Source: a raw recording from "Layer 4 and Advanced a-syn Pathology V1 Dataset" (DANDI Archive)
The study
Alpha-synuclein preformed fibrils, which seed Lewy-like aggregates, were injected into mouse primary visual cortex (V1), and neuronal calcium was imaged there in vivo: layer 4 in Scnn1a-Cre:GCaMP8s mice at 3-6 months, and Thy1-jRGECO1a mice at 11-13 months, an advanced stage.

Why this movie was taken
It is one of many runs, spontaneous or with visual stimulation, collected to follow V1 activity. This is a spontaneous run in live Thy1-jRGECO1a mouse 1229, 11 months after injection; whether it received fibrils or was a control is not stated. Two-photon imaging of jRGECO1a, a red calcium indicator in excitatory neurons, brighter when they fire; it does not label aggregates. Left: fluorescence, fixed contrast. Right: dF/F of the same field against each pixel's 30th percentile in this clip, black 0% to white +70%; fine speckle is noise, embossed edges are tissue motion. The clip is 59.6 s (150 frames, 0.4 s apart) from raw frames 806-1405 of 3000 at 10 Hz, 4 averaged per frame, rigidly aligned and smoothed in time and space, so brief events are blurred. Bleaching is uncorrected. Scale not recorded; the picture may be rotated or mirrored. The excerpt was not chosen for its content.

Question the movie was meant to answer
What spontaneous calcium activity, if any, occurs in this V1 field, where and when, and is any of it shared between cells?

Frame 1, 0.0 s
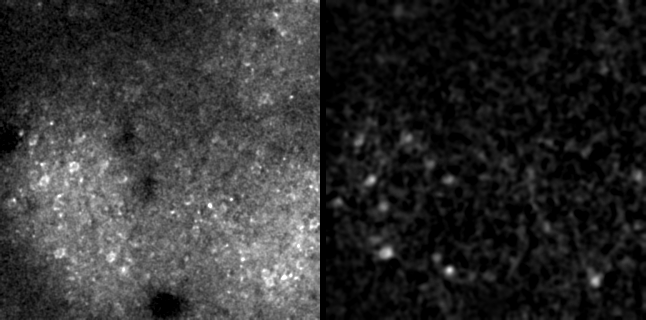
This is a living patch of mouse visual cortex in which excitatory neurons carry jRGECO1a. When such a neuron fires, voltage-gated channels admit calcium, which binds the indicator and brightens it; pumps and buffers then clear the calcium over hundreds of milliseconds or longer. Several cell bodies appear as rings because the indicator fills the cytoplasm and is largely kept out of the nucleus. The haze between them is neuropil, the mesh of dendrites and axons, and the dark gaps are probably blood vessels. The small, steady bright puncta could be neurites in cross-section, or indicator accumulated in lysosomes or lipofuscin, both known from older Thy1-jRGECO1a or aged tissue. With no visual stimulus, the run asks how recurrent cortical drive and brain state recruit these cells, in a mouse whose fibril status is unknown.

The network is already sparsely active: roughly ten soma-sized spots stand above baseline, most within the brighter patch rich in ringed cells, with another isolated cell far across the field. The neuropil stays near baseline, so this is not a field-wide surge, and bleaching alone would not select single cells. Their onsets precede the clip, so whether they fired together or are separately decaying from earlier firing cannot yet be told. The quiet, dim region may simply express or transmit less signal.

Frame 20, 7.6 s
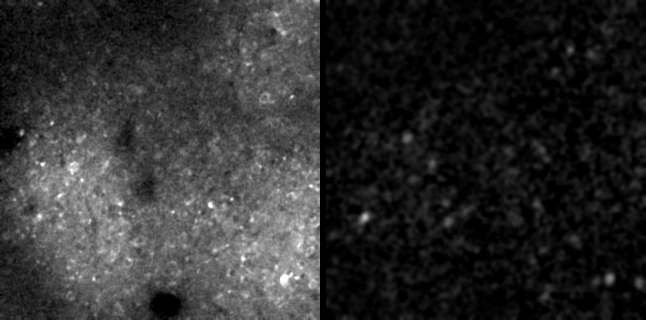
The early coactivity in the brighter patch dissolves, and small, changing groups of neurons take over. Most cells active at the start have dimmed by 1.2 s, although two close neighbours stay elevated; by 2.4 s the patch is nearly quiet while two ringed cells across the field are bright, one of them already raised at 1.2 s. Single neurons in the distant ringed area then fire in turn, one peaking near 3.2 s and another near 4.8 s while the rest of the field is almost silent, and scattered cells follow from 5.2 s. At least two patch neurons from the opening group return together, weakly, at 6.4 s, and one is still raised at 7.6 s as another patch cell brightens.

Fading over about a second fits calcium clearance after short bursts that have ended, and the staggered appearances show most cells are not locked to one field-wide event. The cluster at 6.4-7.2 s is the exception: more cells are raised than at any time since the start, and the diffuse signal rises by about 5-8% in every part of the field while the small steady puncta keep their brightness. Weak shared neuropil drive is therefore plausible, though far from a strong synchronous volley, and one repeat of two patch cells could still be chance.

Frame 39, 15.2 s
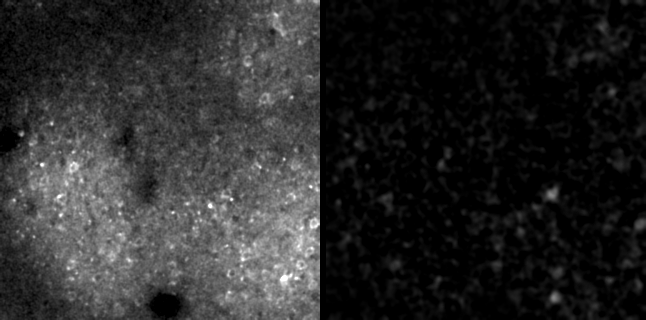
The network falls nearly silent, then recruits a scattered group of neurons spanning the field. Only a few cells are active at 8.8 and 10.0 s. At 11.2 s a patch neuron brightens strongly beside the dark gap at its edge, with weaker cells far away. By 12.8 s that neuron is still raised and about ten others have joined, including two strong neighbours at the field's corner. Most fade by 14.0 s, though one of the corner pair stays bright until then, so it probably fired longer or later. A cell between the patch and that corner, active at 12.8 s and dark at 14.0 s, is bright again at 15.2 s.

This loose coactivity over seconds fits a brief rise in shared recurrent drive or arousal, with each cell adding its own timing. The background lifts slightly at 11.2 and 12.8 s, perhaps weak neuropil activity, though axial motion could do the same. The field's brightest object also rises at 7.6 and 11.2 s, which would be unexpected of inert lipofuscin if motion is not responsible.

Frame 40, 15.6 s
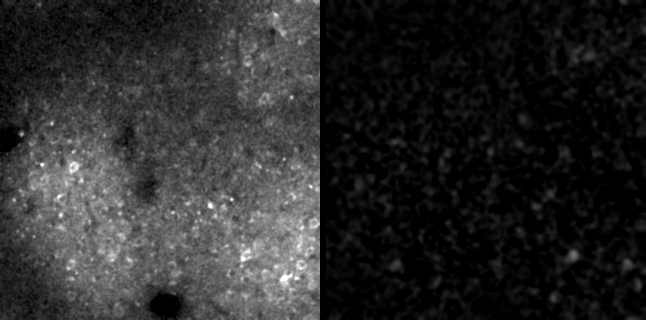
Activity passes from one small set of neurons to another within 0.4 s. The cell between the patch and the active corner, bright again at 15.2 s, falls to a faint remnant, and a ringed neuron at the field's edge dims with it. Nearer the corner, a neuron that was dark at 15.2 s is now the strongest signal, and its cell body is visibly brighter in raw fluorescence, so calcium has probably just entered during a short burst. A second cell close to the corner edge, only faintly raised before, also strengthens.

The rising and fading cells are in different places, so this looks like turnover among neurons rather than one cell's signal shifting. Such staggering could reflect weak recurrent input reaching cells near threshold, but one handover cannot show that the first cells drove the next. The quick drop is what this indicator allows: half-decay times in Thy1-jRGECO1a neurons are about 110-180 ms [PMC6181368]. The small steady puncta keep their brightness, so focus is probably not responsible. Neuropil stays near baseline, arguing against a broad volley, and the patch is nearly quiet.

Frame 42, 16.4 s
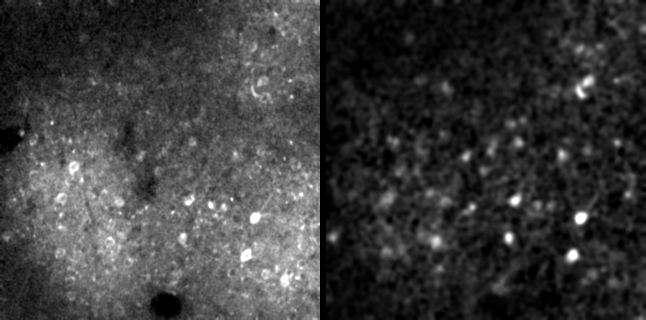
The cortex now recruits many neurons within 0.8 s, the broadest coactivity so far. The cell near the active corner, already rising at 15.6 s, becomes strong by 16.0 s as weaker cells appear across the middle of the field. By 16.4 s roughly twenty soma-sized signals stand out. The strongest is a neighbour of that cell, with a thin process, probably a dendrite, extending from its cell body. A soma beside a crescent, perhaps a cytoplasmic rim or curved neurite, also brightens far across the field, while the patch rejoins weakly. The diffuse signal rises by about 8-13% everywhere, dim region included, as neuropil sharing the drive would.

Near-simultaneous onset fits shared recurrent input or arousal, with calcium building at different rates; the early cell need not have triggered the rest. Axial motion, perhaps from the animal moving, is a partial rival: new outlines sharpen, and some small steady puncta dim, although by only about 5% on average. Because axial motion of a few microns affects submicron structures far more than cell bodies [PMC7318612], so small a change is unlikely by itself to explain somata whose signals roughly double or more. The strongest of them are probably firing, although a few fainter ones could still have been revealed rather than activated.

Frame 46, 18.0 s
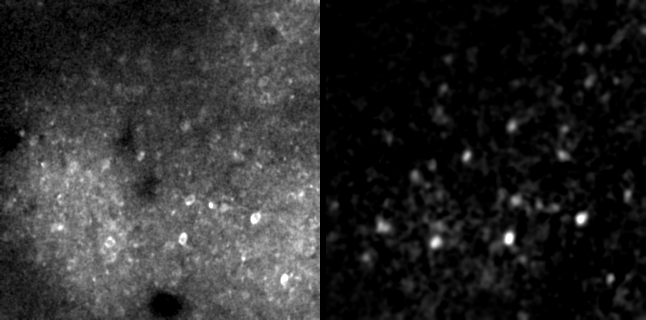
The broad recruitment breaks up, leaving a smaller group of neurons with sustained calcium. Near the active corner, the strongest cell's neighbour fades by 17.2 s, as does the distant soma with the crescent. A mid-field cell holds until 17.2 s, then drops. Meanwhile a ringed patch neuron strengthens by 16.8 s, with diffuse signal beside it, perhaps its dendrites or local neuropil, and a second patch cell peaks around 17.2 s. Two mid-field neurons, that ringed cell and the corner's strongest cell are still raised at 18.0 s, probably because they kept firing or took in more calcium. The diffuse background has collapsed, so any shared drive was brief.

The focal plane clearly shifts, but late. The small steady puncta are dimmest at 17.6-18.0 s, about a quarter below usual and roughly a second after the recruitment peaked, and the patch's brightest ring and the crescent are lost from 17.2 s. Some losses may therefore be cells leaving focus rather than falling silent, and the second patch cell's late peak could be the shift revealing it. The order, activity first and displacement after, suits arousal followed by a body movement, though no movement was recorded. The diffuse signal falls while focus is at its worst, so defocus does not simply raise it.

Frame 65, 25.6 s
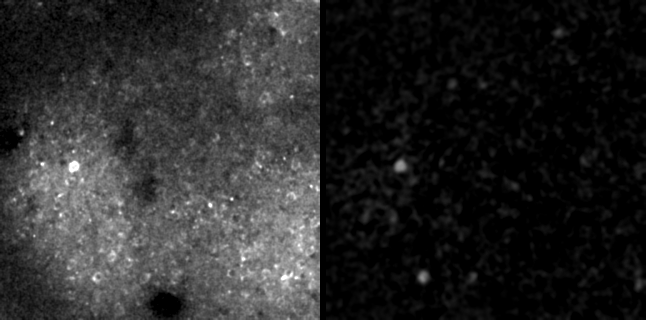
The network winds down to sparse firing as its focal plane returns. The small steady puncta are back to within a few percent of their usual brightness by 18.4-18.8 s, yet the corner's strongest cell and two mid-field neurons are still raised then. The corner cell has largely lost its signal by 19.2 s, while one mid-field neuron stays strong until 19.6 s and is nearly gone by 20.4 s. These cells outlast the focus shift and then decline with their surroundings steady, as expected if they had truly fired and were clearing calcium. A few other cells, including one beyond mid-field, rise briefly near 19.2 s.

The patch's brightest object resolves at 20.4 s as a ring with a dark centre, so it is probably a neuron. At 21.6 s it brightens strongly, together with a cell far across the field and two weak ones near the patch edge, while puncta stay steady; that favours real firing. The distant cell has faded by 23.2 s. The bright neuron drops but remains partly raised through 25.6 s, perhaps from renewed spiking, when a ringed cell lower in the patch also becomes active. The diffuse signal rises only a few percent, so the shared 21.6 s signal could be coincidence or weak common input.

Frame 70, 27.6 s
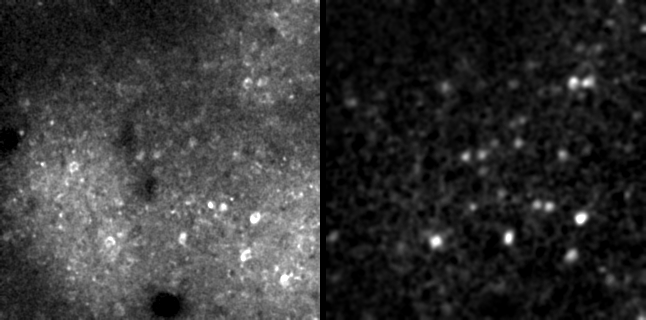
The cortex recruits a second broad group of neurons, much as it did near 16.4 s. First, the lower ringed patch cell loses its signal by 26.0 s, and the patch's brightest neuron fades to a modest ring by 26.8 s, as expected if its firing stopped and calcium was cleared. Faint mid-field signals appear at 26.4 s, several cells rise across the field at 26.8 s, and about fifteen stand out by 27.2 s. Most hold or strengthen through 27.6 s, including a different ringed patch cell and a close pair far across the field; two adjacent mid-field cells build later.

Such widespread, nearly aligned onset fits common recurrent or arousal-related drive, with firing continuing while calcium accumulates. Yet the earlier lower-patch ring and some puncta vanish as new rings sharpen, so axial motion may again be revealing cells. Other puncta persist, which suggests the shift is small, and real firing may be combined with it.

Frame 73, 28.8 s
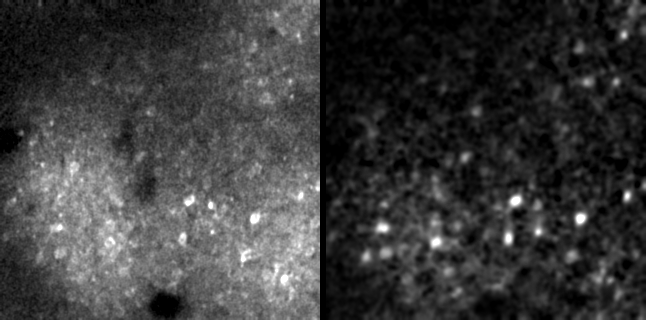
The second recruitment continues, but its membership changes as the focal plane probably shifts. Three neurons, the ringed patch cell, a mid-field cell and one near the active corner, stay strongly raised to 28.8 s, so their calcium is probably being sustained by continued firing. Others turn over: the distant close pair weakens by 28.4 s, and the two adjacent mid-field cells largely fade. A neighbour of theirs, faint at 28.0 s, is strong by 28.4 s. A lower patch cell appears then too, followed by another patch cell and one at the field's edge by 28.8 s.

The diffuse signal rises across the whole field, by about 9-15% at 28.4 s and most in the patch and mid-field, which could be neuropil joining shared drive. However, the patch's upper neuron changes from a sharp ring to a blurred disc, several puncta dim, and thin processes, probably dendrites, emerge near the corner, much as in the 16.4-18.0 s recruitment. As then, the shift deepens after activity has already risen. Axial motion therefore likely explains part of this turnover, and the later arrivals cannot be read as activity spreading between cells.

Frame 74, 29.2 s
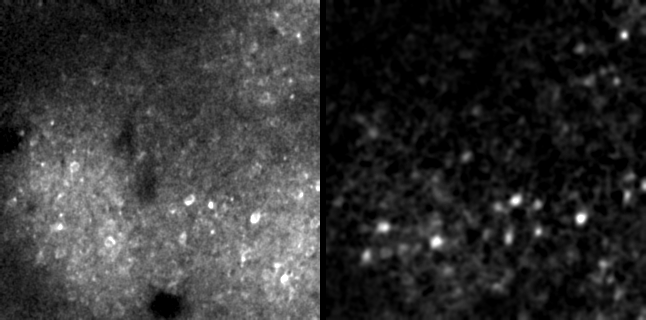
The second recruitment starts to break up, while a core of neurons keeps its calcium high. The ringed patch cell, its strong mid-field partner and the cell near the active corner stay bright, as does another patch neuron, most simply because they are still firing or have not yet cleared a large calcium load. The diffuse signal drops sharply and a lower mid-field cell dims within 0.4 s; a small neighbour of the strong mid-field cell strengthens instead.

The patch's upper neuron is again a ring with a dark centre, several puncta sharpen, and the branched process near the corner fades, so the focal plane is returning. The diffuse drop coincides with that, but need not be caused by it: at 17.2-18.0 s the diffuse signal fell while focus was getting worse, so a lapse in neuropil activity remains the likelier reading. The dimming cell may have lost calcium, left focus, or both. The core neurons, bright on both sides of this shift, are the best candidates for genuine shared activity.

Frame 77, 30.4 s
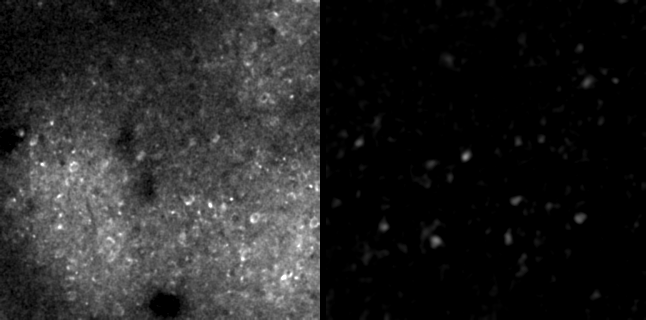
The second recruitment ends as the core neurons clear their calcium together over about a second. The strong mid-field cell and the cell near the active corner are already falling by 29.6 s; the ringed patch cell holds until then and drops afterward, so it may have fired slightly longer. All three are only weakly raised by 30.4 s. The patch and corner cells still show their rings in raw fluorescence, so they have dimmed without leaving focus, which supports the idea that their earlier signal was real firing.

Timing differs elsewhere: the small neighbour of the strong mid-field cell is still raised at 29.6 s and gone by 30.4 s, while a neuron beside the dark gap brightens modestly to 30.0 s and is only starting to fall at 30.4 s, probably from its own continued spiking. The small steady puncta are at their usual brightness from 29.6 s on, so these declines are not loss of focus. The diffuse signal drops across the field to about 5% below baseline. Shared drive has lapsed, and the undershoot could be quieter neuropil or blood absorbing more light after the activity; nothing here separates these.

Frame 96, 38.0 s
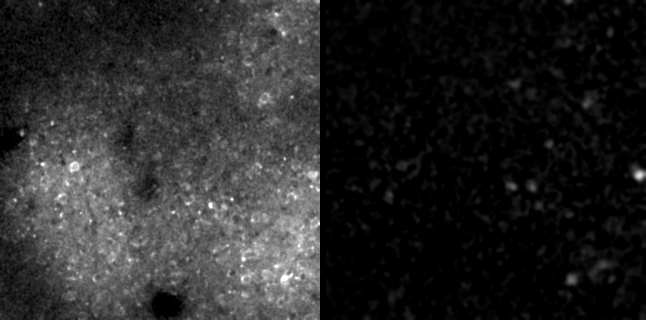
The network falls back from broad recruitment to sparse, asynchronous firing, with different neurons holding calcium for different times. At 31.6 s a last scattered group is active: a ringed patch neuron, another at the patch side of the dark gap, a cell near the active corner and a pair in the dim region, so that region is not simply without active cells. The ringed patch neuron stays raised at 32.8 s, fades, and returns weakly at 36.8 s. A neuron beside the lower dark gap is raised at 32.8, 34.4 and 35.6 s, probably through repeated spiking, since one brief burst should clear sooner. A cell across the field builds from 34.4 to 35.6 s and is gone by 36.8 s, when the field is nearly silent.

At 38.0 s a neuron at the field's edge brightens strongly, with weaker mid-field and corner cells. The puncta and fine dark line remain largely visible, so these changes probably owe less to axial motion, and the absence of a clear neuropil surge argues against a broad volley.

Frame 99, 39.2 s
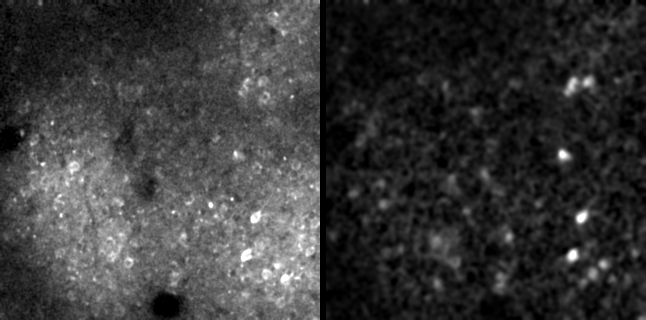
The cortex begins a third broad recruitment, keeping the 11-12 s spacing between the first two, and it builds in steps. The neuron at the field's edge is already clearing its calcium by 38.4 s, as a pair near the active corner and a lower patch cell rise. At 38.8 s three more neurons between mid-field and the corner start to brighten. By 39.2 s all three are intense in raw fluorescence and a close pair farther away has joined, while the corner pair and the lower patch cell weaken.

The trio's continued climb over 0.8 s fits calcium building during bursts, probably under shared recurrent or arousal-related drive. Several of these cells, including two of the trio and the distant pair, also took part in the earlier recruitments. Diffuse signal rises with them by 8-11% in every part of the field. This time the small steady puncta keep their brightness to within a few percent and the fine dark line stays visible, so any axial shift is slight and cannot account for the trio. That makes this the clearest broad recruitment so far. The repeat interval is suggestive, but three episodes cannot establish a rhythm.

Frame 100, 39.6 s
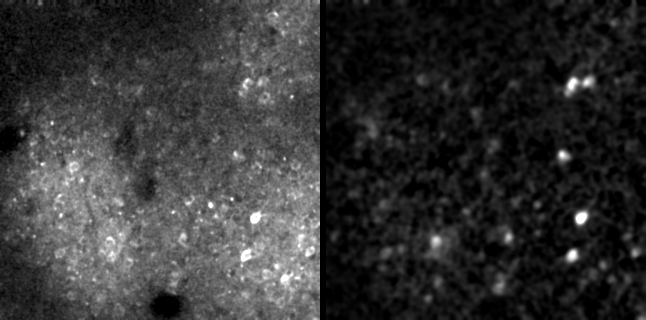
The third recruitment is already changing membership, as its neurons gain and clear calcium on different schedules. Within the trio, the central neuron's signal strengthens and fills its cell body, so it is probably still firing. The neuron nearest the corner stays strong with at most a slight decline, while the third begins to dim, as expected if its burst was shorter. The distant close pair strengthens, a small mid-field cell holds, and the corner pair continues to clear.

In the lower patch, the diffuse signal gives way to a brighter spot centred on one soma, the ringed cell of the earlier recruitments, whose ring is now distinct in raw fluorescence. A nearby patch cell, bright at 38.8 s, loses its ring at the same moment. With the steady puncta unchanged across the field, the simplest reading is that one neuron joins late while the other clears its calcium, rather than a shift swapping one for the other. The diffuse signal is already easing, so common drive may be passing its peak.

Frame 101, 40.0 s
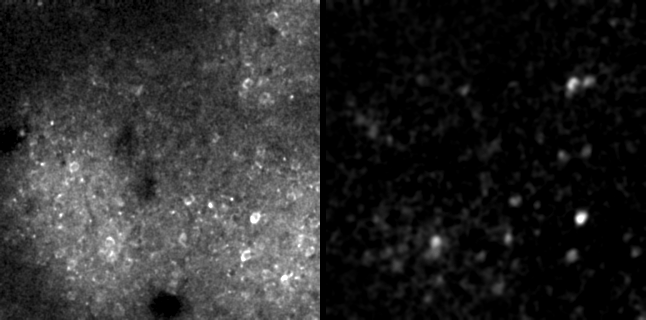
The third recruitment is breaking up, with its neurons clearing calcium at different times. Within the trio, the neuron nearest the corner loses most of its signal in 0.4 s but keeps a distinct ring in raw fluorescence, so its firing has probably stopped. The central neuron remains the strongest, although its nucleus now shows as a dark centre and its rim has dimmed, which suggests calcium is beginning to fall there too. The third neuron nearly disappears. In the distant pair, one member stays raised while its partner fades; the lower-patch soma also holds its signal, supporting a late burst there.

Falls this quick are expected of jRGECO1a once firing stops, and the steady puncta have barely changed since 38.8 s, so focus need not be invoked for the third neuron's loss or the partner's. The weak new signals beside that third neuron and at mid-field are probably late joiners, the mid-field one being a cell that was strong in the earlier recruitments. The diffuse background falls to near baseline with the somata, much as when the earlier recruitments ended, as a lapse in shared drive would produce.

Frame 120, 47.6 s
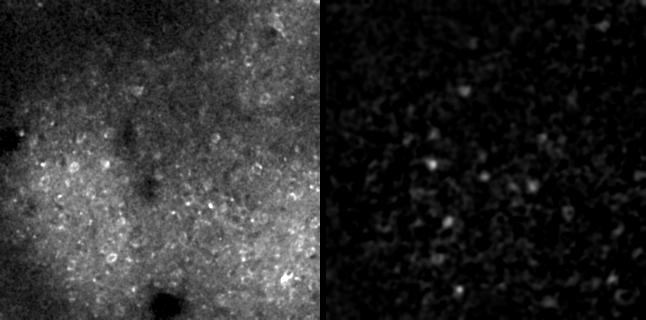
The third recruitment ends, and the network returns to sparse, shifting activity. By 41.2 s the trio and distant pair have lost their strong signals, while a neuron at the patch margin beside the upper dark gap stands out; it is faint at 42.4 s, when another cell, near the patch's other dark gap, rises. The diffuse signal swells by about 5-7% everywhere around 42.0 s with focus steady, a weak neuropil-like rise with few somata. At 44.0 s the patch's brightest neuron fills visibly in raw fluorescence while the fine dark line persists, favouring real firing. It stays weakly raised at 45.2 s and is again a modest ring by 46.4 s, as expected if calcium clears after a burst. The trio's central neuron returns weakly at 45.2 s.

About ten small signals are scattered across the field at 46.4 s, and a largely different set by 47.6 s. Puncta dim and other rings sharpen from 45.6 s, so axial motion has probably selected some of these cells. This shift is informative: a few neurons of the earlier recruitments show only modest signals, others hardly appear, and the diffuse signal sits 3-5% below baseline. Refocusing of this kind therefore does not by itself produce a broad recruitment or a diffuse rise.

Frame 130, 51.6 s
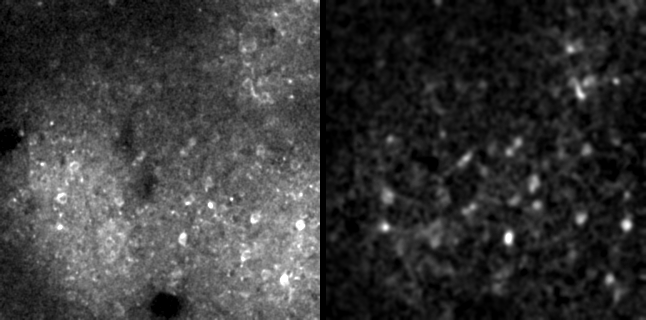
The network goes from sparse firing to a fourth broad recruitment. A patch neuron beside the lower dark gap, already raised at 47.6 s, peaks at 48.4 s. Its neighbour strengthens by 48.8 s, and both are nearly gone by 49.6 s, as expected of brief, staggered bursts. A neuron in the dim region, weakly raised at 47.6 s, returns at 50.4 s and is stronger at 50.8 s. The fine dark line is visible through these events, favouring real firing.

By 51.6 s many cells are raised together and the diffuse signal is 7-11% above baseline across the field. Two somata, one mid-field and one near the active corner, fill brightly in raw fluorescence, so strong calcium entry is plausible; the corner one was already strong at 51.2 s. The dim-region neuron has faded over 0.8 s, as calcium clearance would allow. Many of the recruited cells are those of the earlier recruitments, and the crescent and elongated processes seen near 16.4 s have reappeared. The small steady puncta are dimmer by only a few percent, so the focal plane has moved little and most of the change is probably calcium, perhaps including active dendrites. The spacing of about 11-12 s now looks more regular, and could belong to arousal, movement accompanying it, or both.

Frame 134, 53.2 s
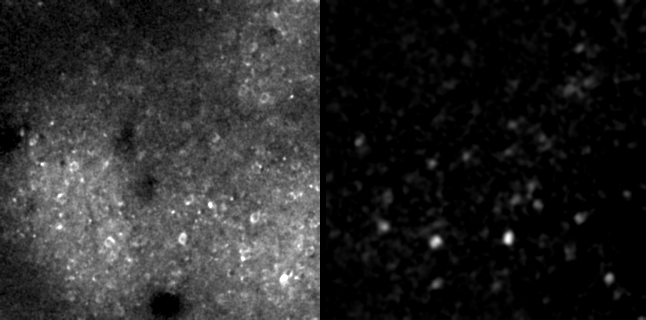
The fourth recruitment peaks and then dissolves, leaving two neurons with sustained calcium. The diffuse signal and many somata are highest around 52.0-52.4 s. A lower-patch neuron emerges from the haze at 52.0 s and becomes intense by 52.4 s, when a cell between mid-field and the active corner is also strong, so some cells probably join late or keep firing longer. The mid-field neuron stays bright throughout. By 53.2 s it and the lower-patch cell dominate while most others have fallen, and the mid-field soma shows a ring again in raw fluorescence, as expected if its calcium is starting to clear.

The bright soma near the corner loses about half its signal within 0.4 s after 51.6 s and most of it by 52.4 s. That suits a short burst, since half-decay in Thy1-jRGECO1a neurons is about 110-180 ms [PMC6181368] and frame averaging slows it further here. Elongated processes fade, the patch's brightest ring shrinks to a fragment and some puncta dim slightly before recovering by 52.8-53.2 s, so a small excursion of focus probably adds to the turnover. The two neurons that remain bright once the puncta have recovered are the better evidence for sustained firing.

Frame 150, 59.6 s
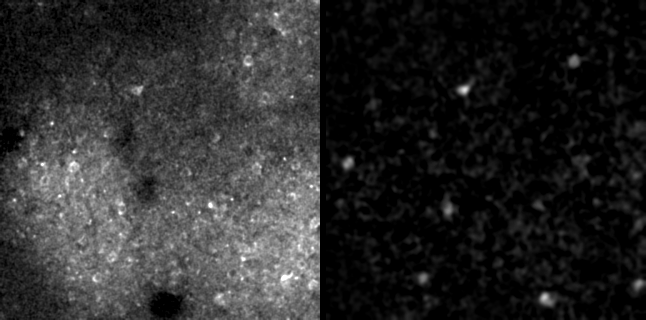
The network leaves the fourth recruitment and goes through two smaller episodes of coactivity. By 54.4 s the mid-field neuron has dropped to its faint resting level; the decline takes over a second with the small steady puncta unchanged, so it is calcium clearance rather than loss of focus. Several patch cells and a corner pair are now raised; one corner cell weakens by 56.0 s and brightens again by 56.8 s, probably through renewed firing, while beside the lower dark gap a faint patch neuron strengthens by 55.2 s. The diffuse signal lifts by about 4-5% around 55.2-55.6 s with focus steady, so weak neuropil drive may accompany this group.

After near silence at 56.4 s, the patch's brightest neuron fills, and a distant pair and several edge cells become active by 57.6 s. The fine dark line and the puncta are steady throughout, so this is among the best evidence for real shared firing, though chance overlap remains possible. The patch neuron returns to a ring by 58.4 s and the strongest edge cell declines, as expected of calcium clearance, while a lower patch cell joins late. At 59.6 s a few cells remain raised, including a triangular dim-region neuron; the grain of this last frame comes from weaker time averaging, not a change of focus.

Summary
Excitatory V1 neurons admit calcium when they spike; jRGECO1a reports the rise, and clearance, seen through the time averaging, returns each cell to baseline over about a second. Without a stimulus, the network mostly ran sparsely, with small, changing sets of neurons active and near silence around 10.0, 36.8 and 56.4 s. Broader recruitments, involving up to about twenty clear cells, peaked around 16.4, 28.4, 39.2 and 52.0 s, each breaking up within a few seconds as neurons lost signal at different times. Smaller groups shared activity at 6.8, 12.8, 21.6 and 57.6 s.

The four recruitments drew on overlapping sets of cells and came with a field-wide diffuse rise of about 10%. Axial shifts accompanied them unevenly: steady puncta dimmed by about a quarter in the first and a fifth in the second, mainly after activity had peaked or nearly so, by under a tenth in the fourth, and hardly at all in the third. A separate shift at 45.6-46.4 s dimmed puncta without a broad recruitment or diffuse rise. Most of the shared signal is therefore probably calcium, in somata and neuropil, although some cells were revealed or hidden by motion.

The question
The movie largely answers it. Spontaneous activity is clear: scattered somata rise and fall throughout, in the bright patch, mid-field, near the active corner and occasionally in the dim region (0.0, 59.6 s). Some of it is shared. The third recruitment occurred in nearly steady focus; core neurons stayed bright after focus returned at 18.4-18.8 and 29.6 s, then declined together; and distant cells were coactive at 21.6 and 57.6 s. Arousal or movement is a plausible common drive, since both modulate V1 [PMC6562203], but neither was recorded. The exact membership of the first and second recruitments is uncertain because of axial motion. Blurring hides onset order and spikes, and nothing here separates fibril from control effects.

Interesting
1. The large recruitments were 11-12 s apart. This could reflect slow arousal fluctuations or repeated movement, with tissue displacement following. The spacing is fairly clear here, but another spontaneous run from this mouse had broad events at irregular intervals of roughly 5-20 s, so it may not be a fixed rhythm. Test with the full recording, pupil and locomotion tracking, and volumetric imaging with a calcium-independent marker.

2. The same spatial pattern returned in all four recruitments: frames from different recruitments correlate at about 0.2-0.55, against nearly zero between quiet periods. It includes the lower-patch ringed neuron, the near-corner neuron and a mid-field neuron. A recurring ensemble is the likelier reading, though a shared depth brought into focus must contribute in the first and second. I am sure of the recurrence, moderately sure of an ensemble. Test coactivity against shuffled data after axial correction, then stimulate one cell holographically.

3. The patch's brightest neuron filled at 21.6, 44.0 and 57.6 s, between large recruitments. It may follow a different input or brain state, though its defocus during recruitments could hide firing then. Confidence is low to moderate; volumetric imaging over many cycles would test it.

